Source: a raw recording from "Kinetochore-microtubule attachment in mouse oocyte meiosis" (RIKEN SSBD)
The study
The authors ask how the stability of attachments between kinetochores and microtubules is controlled in space and time during meiosis I, examining Aurora B/C kinase, PP2A-B56 phosphatase, Cdk1 and BubR1.

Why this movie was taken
It is one of a set of live confocal recordings of oocytes expressing mEGFP-BubR1, wild type or a mutant (the archive names 3A). Which this oocyte had is not recorded; the file name says "BubR1-CAD", which is not explained. Left panel: mEGFP-BubR1 (green) and H2B-mCherry, marking chromosomes (magenta), as a maximum projection of 17 planes 1.5 µm apart, so depth is lost. Right panel: transmitted light, middle plane only. There are 65 frames about 15 min apart, 0 to 958.5 min from the first frame, whose stage is not recorded; 21 are missing and black. The field is 30 µm, 0.068 µm per pixel. Images are smoothed, with gamma 0.8 and one fixed contrast per channel, so a weak channel may show mostly background; bleaching is uncorrected. Whole-field jumps are probably re-centring. Nobody chose this recording for what it shows.

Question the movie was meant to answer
Where is BubR1 over time, how do the chromosomes behave, and does this depend on the BubR1 version expressed?

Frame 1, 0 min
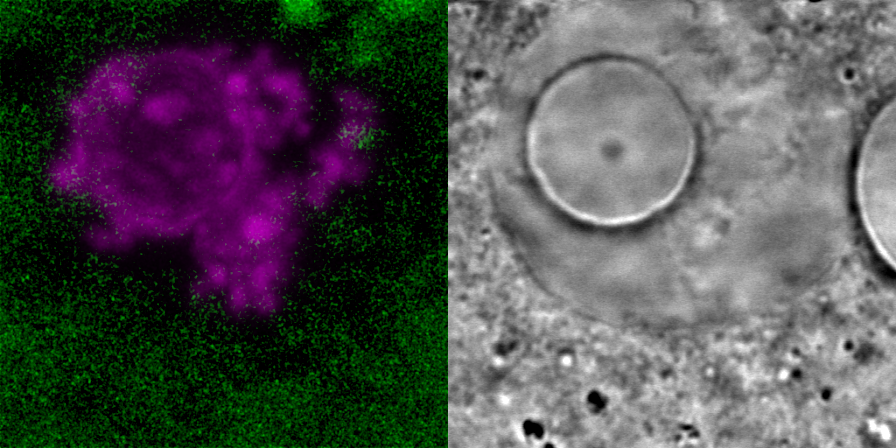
This mouse oocyte is still held in prophase I, its nucleus (the germinal vesicle) intact: a smooth, granule-free region about 24 µm across, bounded from the granular cytoplasm, with a spherical nucleolus about 11 µm wide. H2B-mCherry shows decondensed chromatin wrapped around the nucleolus and extending in clumps into the nucleoplasm, with no individual bivalents. mEGFP-BubR1 lies mainly in the cytoplasm and is low in the nucleus, so the envelope probably still keeps most of it from the chromosomes. A weak patch overlaps one chromatin clump, but in a projection this could be cytoplasmic signal above or below, so I would not call it a kinetochore. The second sphere at the nuclear edge is unidentified, possibly an injection oil droplet.

In mouse oocytes generally, Cdk1 activation breaks down the envelope, 20 bivalents condense, and a spindle forms without centrosomes. Aurora B/C destabilises kinetochore-microtubule attachments, while BubR1 brings PP2A-B56 to kinetochores to oppose it, and stable attachments build up over hours before anaphase I. The 3A mutant probably removes phosphorylation sites needed for that recruitment. The experiment asks when BubR1 reaches kinetochores, and whether its version alters alignment and segregation; this one oocyte, of unrecorded version, cannot answer the last part.

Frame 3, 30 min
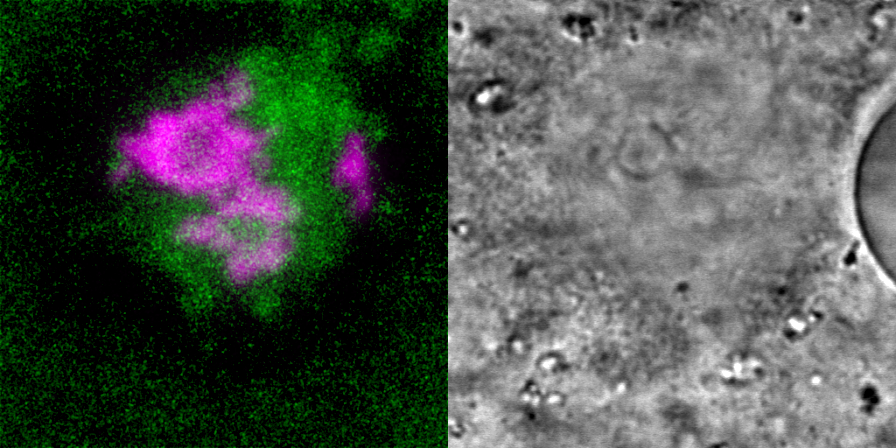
The oocyte has entered meiosis I: germinal vesicle breakdown has happened within these 30 min, presumably driven by rising Cdk1 activity. The nuclear boundary is gone, and the nucleolus has shrunk to a faint ring about 3.5 µm across, as expected when it disassembles. The chromatin has condensed into denser clumps with brighter H2B-mCherry, the largest still wrapped around that remnant and another lying apart near the former nuclear edge. Individual bivalents cannot yet be resolved.

mEGFP-BubR1 has reversed its distribution, now forming a diffuse cloud through the former nuclear region, brighter than the surrounding cytoplasm. Loss of the barrier explains its entry but not its enrichment; the protein may be retained there by binding partners, or organelles may leave it less room outside. No distinct kinetochore foci stand out, so access to chromosomes is established but kinetochore loading is not.

The second sphere persists while the nucleolus disassembles, which favours an injected oil droplet.

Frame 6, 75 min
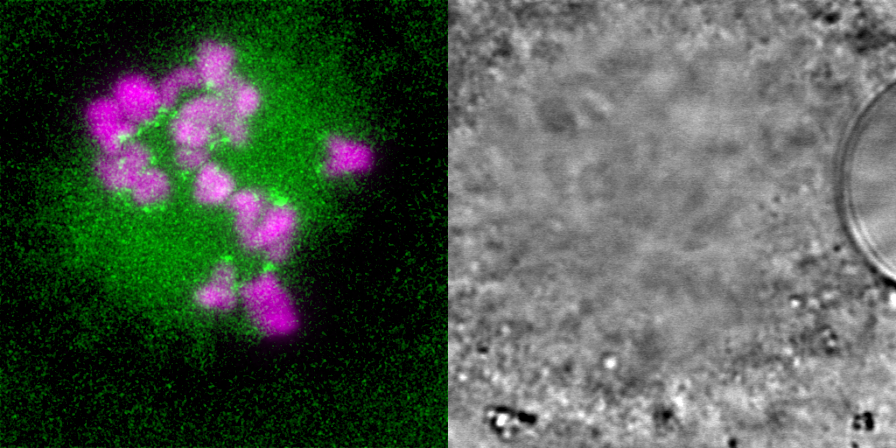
The oocyte has moved into early prometaphase: its kinetochores have loaded BubR1 and its chromosomes are separating from one another. Compact mEGFP-BubR1 foci first appear at chromatin edges by 45 min, while most chromatin is still one dense mass. By 75 min that mass has resolved into rounded bodies, probably bivalents, some overlapping, in an irregular arc about 20 µm across. The nucleolar remnant is no longer visible.

Many foci, some drawn into short strings, lie on chromosome edges facing the interior of the cloud, as expected for kinetochores. In mouse oocytes generally, chromosomes spread over a central microtubule ball before the spindle becomes bipolar, so microtubules are probably orienting these kinetochores inward, but they are unlabelled here. Bright BubR1 fits kinetochores lacking stable attachments; it does not show whether PP2A-B56 is recruited.

The diffuse BubR1 cloud still coincides with granule-poor cytoplasm, supporting organelle exclusion as part of its enrichment. No metaphase plate has formed.

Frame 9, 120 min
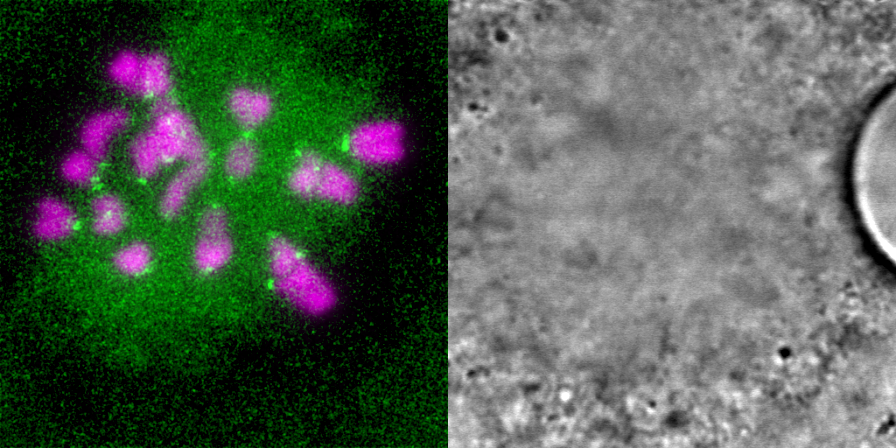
The bivalents are dispersing over the BubR1-rich cloud, as expected in early prometaphase before a bipolar spindle organises them. The crowded arc loosens by 90 min, and by 105 min mostly separate chromosomes ring and overlie the cloud; their spread widens from about 19 to 25 µm along one axis. Several at the rim are elongated outward, with BubR1 foci on or near their inner ends, so their kinetochores face the centre while their arms point away. That strengthens the microtubule-ball interpretation: in mouse oocytes generally, microtubules and chromokinesins push arms outward while kinetochores make weak, mostly lateral contacts. Microtubules remain unlabelled, so this mechanism is probable, not shown.

BubR1 foci persist, with no clear general loss, consistent with attachments that are still immature. The chromosomes over the centre may lie above or below the ball, since depth is lost. Neither the cloud nor the chromosomes show a clear spindle axis, and there is no metaphase plate.

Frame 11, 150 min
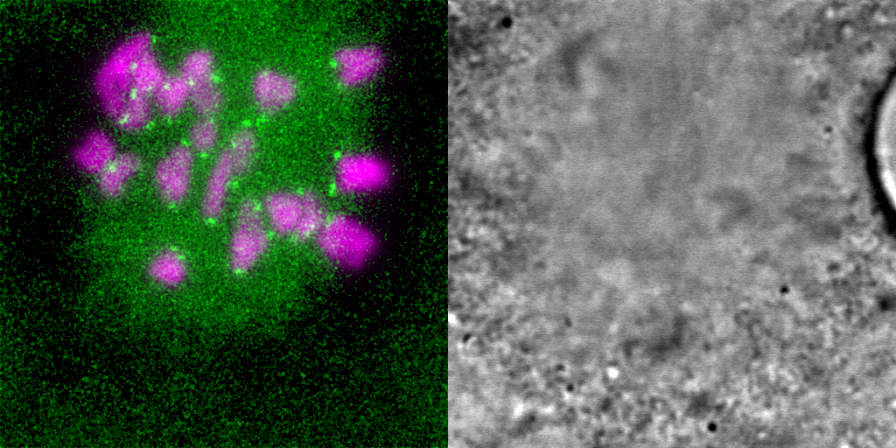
The oocyte remains in prometaphase, but its homologous kinetochores are now more clearly pulled apart within several bivalents, probably by early microtubule forces. One rim bivalent shows this best: two BubR1 foci, about 2 µm apart, flank its inward face while its arms point out of the cloud. Some bivalents over the centre are elongated with foci at or near opposite ends, the first arrangement resembling bi-orientation, although a few were already like this at 120 min.

This fits kinetochores being drawn along the surface of a microtubule ball, but lateral contacts could produce it as well as end-on ones, so it does not show stable attachment. BubR1 persists on stretched bivalents, so stretching alone has not cleared it.

Outward dispersal seems to have stopped: the spread falls from about 25 to 21 µm on its wide axis, although rotation in projection could contribute. Several central bivalents lie roughly parallel, a possible hint of a spindle axis, but the cloud is not clearly bipolar and there is no plate.

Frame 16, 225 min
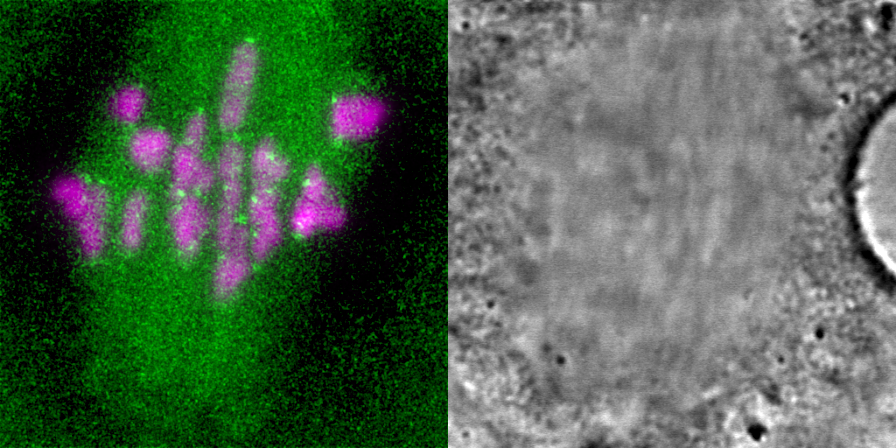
The oocyte has converted its ball-like arrangement into a bipolar one, and its bivalents are congressing toward a common equator. From 195 min the central bivalents lengthen and become parallel, and by 210 min most form a broad band across the BubR1-rich cloud, which has itself elongated along the same axis. Faint striations in transmitted light by 225 min probably mark spindle fibres, supporting the axis hinted at earlier.

Several bivalents carry BubR1 foci at or near opposite ends along this axis, as expected if homologous kinetochores are being pulled toward opposite poles. Attachments are therefore probably becoming bi-oriented, though the stretching cannot show how stable they are.

Congression is incomplete: a bivalent about 6 µm long lies poleward of the band, others remain offset, and one at the rim is farther from the equator at 225 than at 210 min. The brightest BubR1 foci are about a fifth dimmer than at 150-165 min, while the diffuse cloud stays about as bright. Bleaching alone would be expected to dim both, so kinetochores may be shedding some BubR1 as attachments form, although a change of depth could contribute.

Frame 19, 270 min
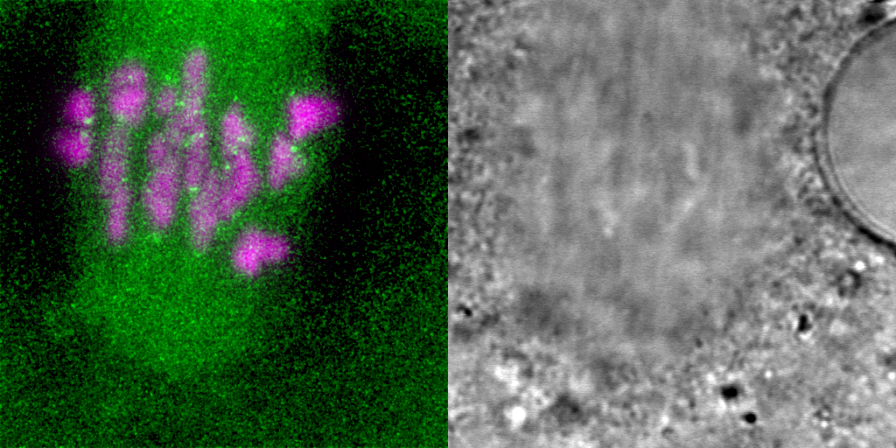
The oocyte is still in prometaphase: congression continues, but its bivalents remain mobile. The long bivalent that lay poleward of the band has been incorporated, and the central group narrowed from about 17 to 11 µm along the spindle axis by 255 min, then loosened to about 13 µm. No tight plate has formed.

Rim bivalents show that movement is reversible. One drifted farther poleward until 255 min, its two inner-edge BubR1 foci separating from about 3 to 4 µm, then returned about 5 µm toward the equator within 15 min. Another, overlapping a neighbour at 225 min, had moved toward the opposite pole by 240 min and remains offset. These excursions probably reflect unbalanced pulling and attachments being released and remade, which Aurora B/C promotes in mouse oocytes, though motors on lateral contacts could also cause them.

BubR1 foci remain distinct at several bivalent ends and within the band, so there is no general release, but their slow dimming continues: the brightest are now nearly 30% weaker than at 150-165 min, while the diffuse cloud has not faded. A gradual, partial loss as attachments mature fits this, though it is not direct evidence of attachment.

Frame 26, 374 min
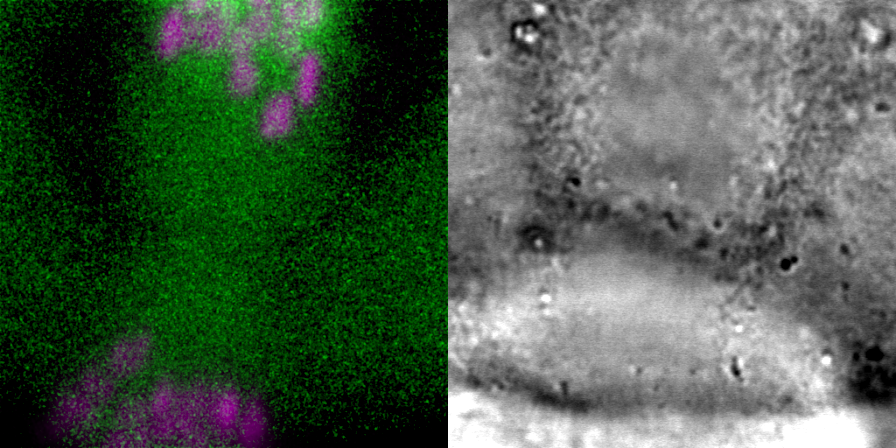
The oocyte has entered anaphase I and segregated its homologous chromosomes, without a tight metaphase plate visible beforehand. At 329 and 344 min the bivalents still form a loose band 12-14 µm deep, with offset bivalents and several BubR1 foci. By 359 min they have resolved into many smaller bodies spread over about 18 µm along the spindle axis, so cohesion along the arms is probably being removed as APC/C activates separase. By 374 min two groups lie about 14 µm apart at their nearest edges; two or three chromosomes trail on the inner side of one, and the field cuts off both.

Distinct BubR1 foci are mostly lost by 359 min, suggesting release around anaphase onset, though motion and the bright cloud could hide weak ones. In mouse oocytes the checkpoint tolerates some misaligned bivalents.

One group has reached the cortex, where a granule-poor cap bounded by granular cytoplasm is probably the forming polar body; complete cytokinesis is not shown. Neither the segregation accuracy nor the BubR1 version can be judged.

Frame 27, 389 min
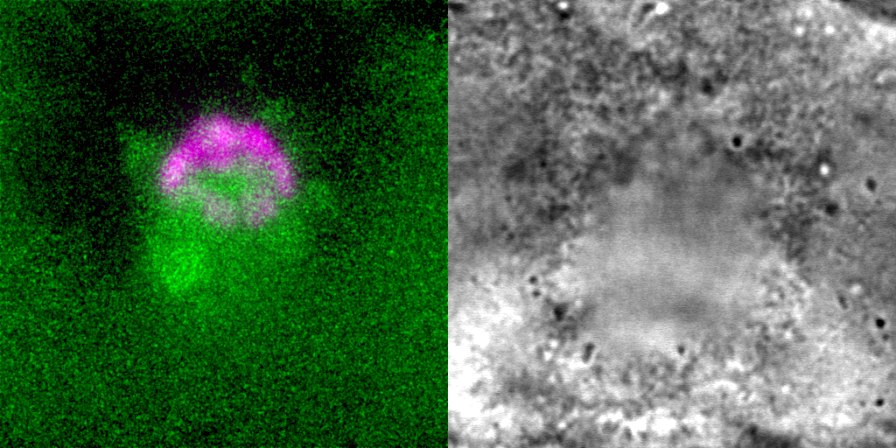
The oocyte appears to be finishing anaphase I: the chromosomes retained inside it have gathered into a compact mass. This is probably the inner group re-centred, because it sits in granular cytoplasm, away from the cap seen at 374 min. Separate bodies, including the two or three trailing chromosomes, have given way to an arc about 9 µm wide with brighter H2B-mCherry. Two fainter bodies lie on its midzone-facing side; they could be laggards catching up, or the deeper side of a tilted chromosome ring.

Falling Cdk1 activity and poleward movement normally bring chromosomes together like this. The other set is out of view, although about 15 µm of cytoplasm is visible on the midzone side, so separation has probably not reversed. Polar body completion cannot be followed here.

No distinct BubR1 foci mark the chromosomes, supporting release, though crowding could hide them. Diffuse BubR1 remains brightest in the granule-poor midzone-side cytoplasm, including one patch of unknown identity.

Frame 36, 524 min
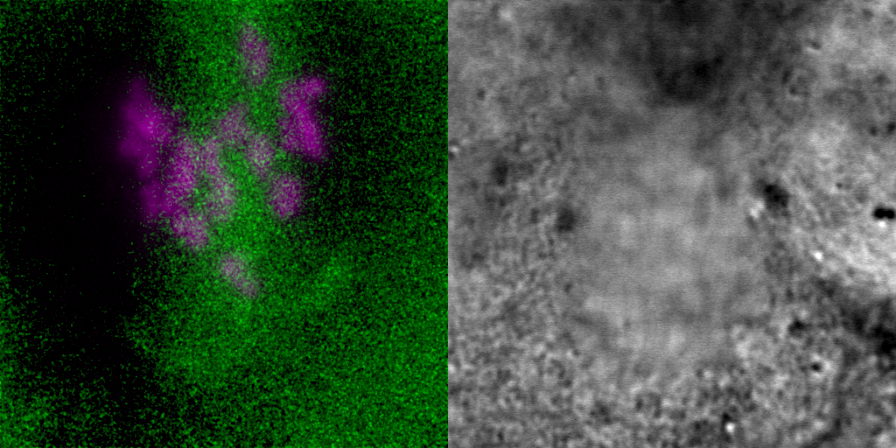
The oocyte has passed from telophase I into prometaphase II, with its retained chromosomes separating again. Until 449 min they stay in a compact cup about 9 µm across, closing into a ring-like outline around a BubR1-filled centre. This favours the fainter bodies at 389 min being the deeper side of a tilted ring rather than laggards. BubR1 meanwhile gathers into a narrow midzone-side band at 419-434 min, perhaps organelle-poor cytoplasm around a narrowing central spindle, and by 449 min the band broadens as the granule-poor zone widens to about 12 µm.

At 464 min the release is under way: the cup has opened to about 10.5 × 12.5 µm and individual bodies, probably mostly sister-chromatid pairs, stand apart within the BubR1-rich cytoplasm. By 524 min they spread over about 14 × 18 µm, with no plate. No nucleus is seen to re-form. In mouse oocytes, a short interkinesis lasts about 40 min before chromosomes individualise again (PMC6680117); Cdk1 rises without an S phase and a new spindle assembles.

A few weak BubR1 points appear on or beside chromosomes at 464 min, rare at 419-449 min and again at 524 min. They probably mark kinetochores beginning to reload BubR1, although the bright cloud makes this tentative and the frames at 479-509 min are missing. I cannot exclude some polar-body chromosomes in the field.

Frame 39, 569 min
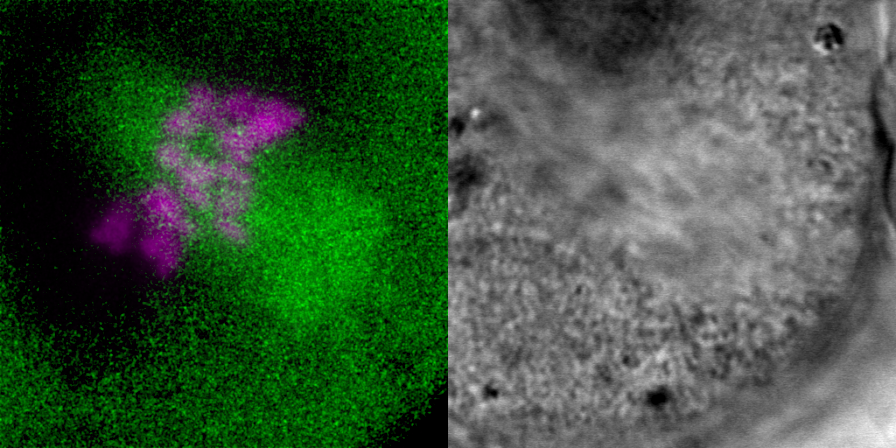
The oocyte has built a bipolar spindle and is congressing its chromosomes, which strengthens the reading of prometaphase II. Most of the change comes by 539 min, when the scattered bodies draw into a band across the BubR1-rich cytoplasm. That band loosens at 554 min, with one chromosome clump projecting from its end, and at 569 min it is still irregular, about 16 µm long and 8 µm deep along the spindle axis. It is therefore not yet a settled metaphase II plate, though tilt could exaggerate its depth.

Diffuse BubR1 flanks both sides of the band, and striations crossing it in transmitted light, clear by 554 min, probably mark spindle fibres. All visible chromosomes now share one axis, making a mixture with polar-body chromosomes less likely. Sister kinetochores are presumably attaching toward opposite poles, but neither attachments nor sister pairs are resolved.

Distinct BubR1 foci still cannot be identified; weak signal and overlap prevent calling kinetochores empty. The brighter lobe may reflect less shading rather than polarity.

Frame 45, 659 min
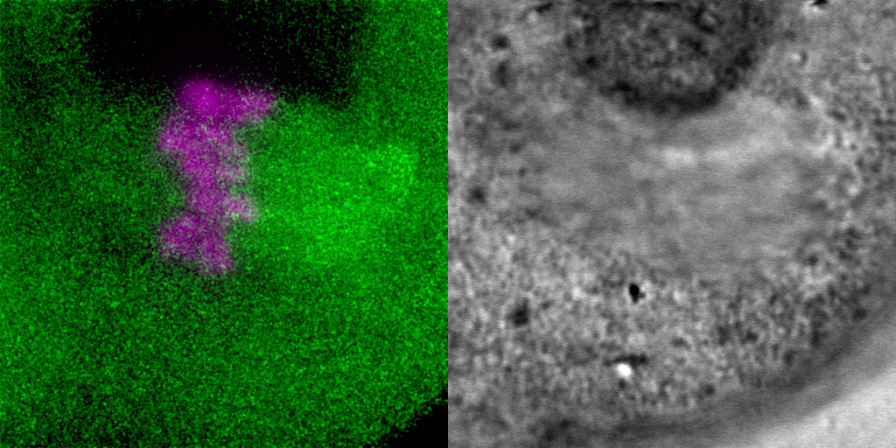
The oocyte is drawing its chromosomes into a more compact plate, probably approaching metaphase II, while the whole spindle turns. At 584 min the band is still loose: separate bodies, several displaced into one half-spindle, spread over about 10 µm along the spindle axis. By 614 min most have gathered into a narrower band. One body lies about 4 µm off it at 629 min but is no longer separate at 644 min, so it has probably rejoined. By 659 min the band is about 13 µm long and mostly 5-6 µm deep, although its ends remain ragged. This probably reflects sister kinetochores gaining balanced attachments to opposite poles.

Over the same period the plate turns by about 40° while the nearby cortex and droplet keep their places. The spindle axis, which pointed at the nearest cortex, now runs obliquely to it. The spindle therefore rotates inside the oocyte, perhaps through cortical or actin forces, which are unlabelled; out-of-plane tilt could also make the band look narrower.

The granule-poor, faintly striated zone still spans both sides of the chromosomes, consistent with a bipolar spindle. Diffuse BubR1 remains brighter in one half even as the dark shadow leaves the other, so shading may not explain all of that asymmetry. Tiny bright points at the plate edge are too isolated to establish kinetochore loading.

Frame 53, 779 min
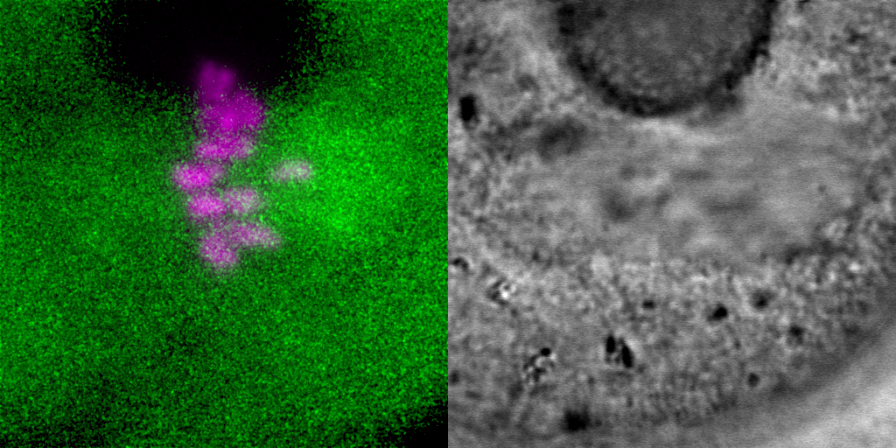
The oocyte holds its chromosomes on a bipolar meiosis II spindle in a metaphase-like state, but alignment is not fully stable. The plate stays about 13-14 µm long, yet by 779 min it is a ragged row of partly separate bodies, probably sister-chromatid pairs. One body lies about 3 µm off it toward the BubR1-brighter half at 674 min and is not separate at 719 min. Others protrude toward the opposite pole at 719-734 min, and an isolated body again lies in the brighter half at 779 min, so the compaction at 659 min had not settled.

Attachments are probably still being lost and remade, though I cannot follow one chromosome across these gaps. Prematurely separated chromatids are an alternative.

Striations along the spindle are clearest at 719-734 min. No anaphase II is seen, consistent with the usual Emi2-dependent metaphase II arrest. BubR1 stays diffuse and about twofold brighter in one half although both halves are granule-poor; tilt of the spindle and shading by the droplet could produce this difference, so it need not be molecular. The off-plate body overlaps this cloud and does not establish kinetochore loading.

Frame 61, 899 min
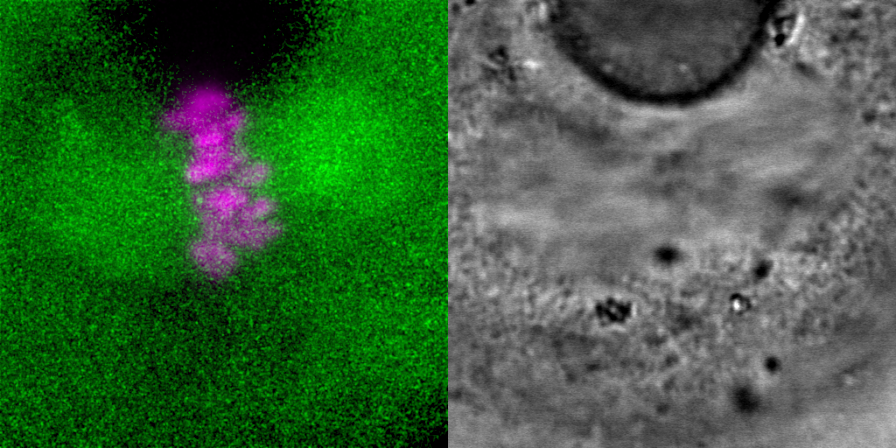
The oocyte keeps its chromosomes near the equator of a bipolar meiosis II spindle, but they still move on and off the plate. By 794 min the ragged row has drawn into a band mostly 3-4 µm deep, with only one body clearly projecting, beside the droplet. It loosens again within 15 min: at 809 min one body lies about 3 µm off toward the pole with less BubR1, and the plate end beside the droplet forks. At 824 min bodies protrude on both sides, and at 839 min two reach toward the other pole. At 899 min the band is closer-packed but uneven, up to about 7-8 µm deep. Such repeated loosening, now toward both poles, probably reflects attachments being adjusted, though spindle rocking could change the projected depth, and unpaired chromatids remain possible.

No anaphase II is seen, so a metaphase II-like arrest remains the best reading.

Diffuse BubR1 forms lobes in both half-spindles, almost equal at 794-809 min before one brightens moderately again. The asymmetry is therefore variable, perhaps from spindle tilt, and does not show fixed polarity. Distinct kinetochore foci remain unidentified, although crowding and the bright lobes could hide them.

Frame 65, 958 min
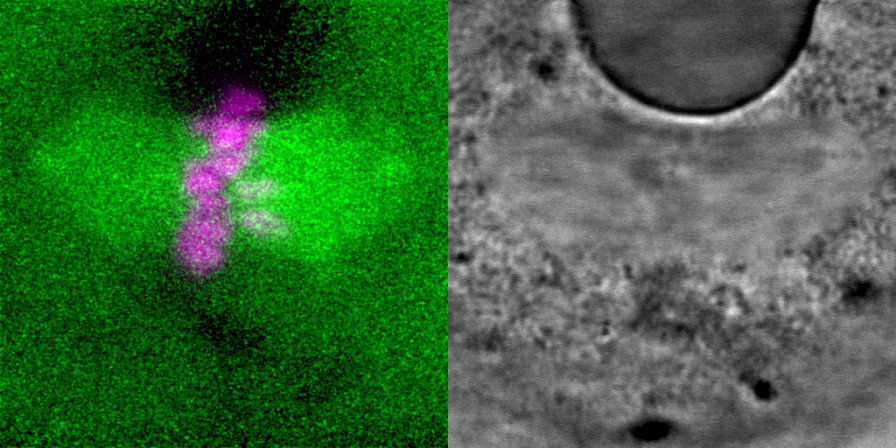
The oocyte ends the recording in a metaphase II-like state, with most chromosomes pulled into a tighter row but two still clearly off it. The row is now about 12-13 µm long and mostly 3-4 µm deep. The two bodies lie side by side roughly 4 µm toward the BubR1-brighter pole, each about 3 µm long and roughly aligned with the spindle axis. They may be the bodies protruding on that side at 899 min. Their H2B-mCherry is about as strong as in the bodies seen off the plate at 674-839 min and is not unusually weak; they look pale because bright BubR1 overlies them. They could therefore be sister pairs not yet held at the equator or prematurely separated chromatids, and brightness does not decide between these. No matching group moves toward the opposite pole, so this is not anaphase II.

Diffuse BubR1 now fills both half-spindles, tapering toward each pole over about 25 µm and matching the granule-poor zone. This may reflect spindle association as well as organelle exclusion. The off-plate bodies show no distinct foci, though the bright cloud could hide them, and the BubR1 version remains unknown.

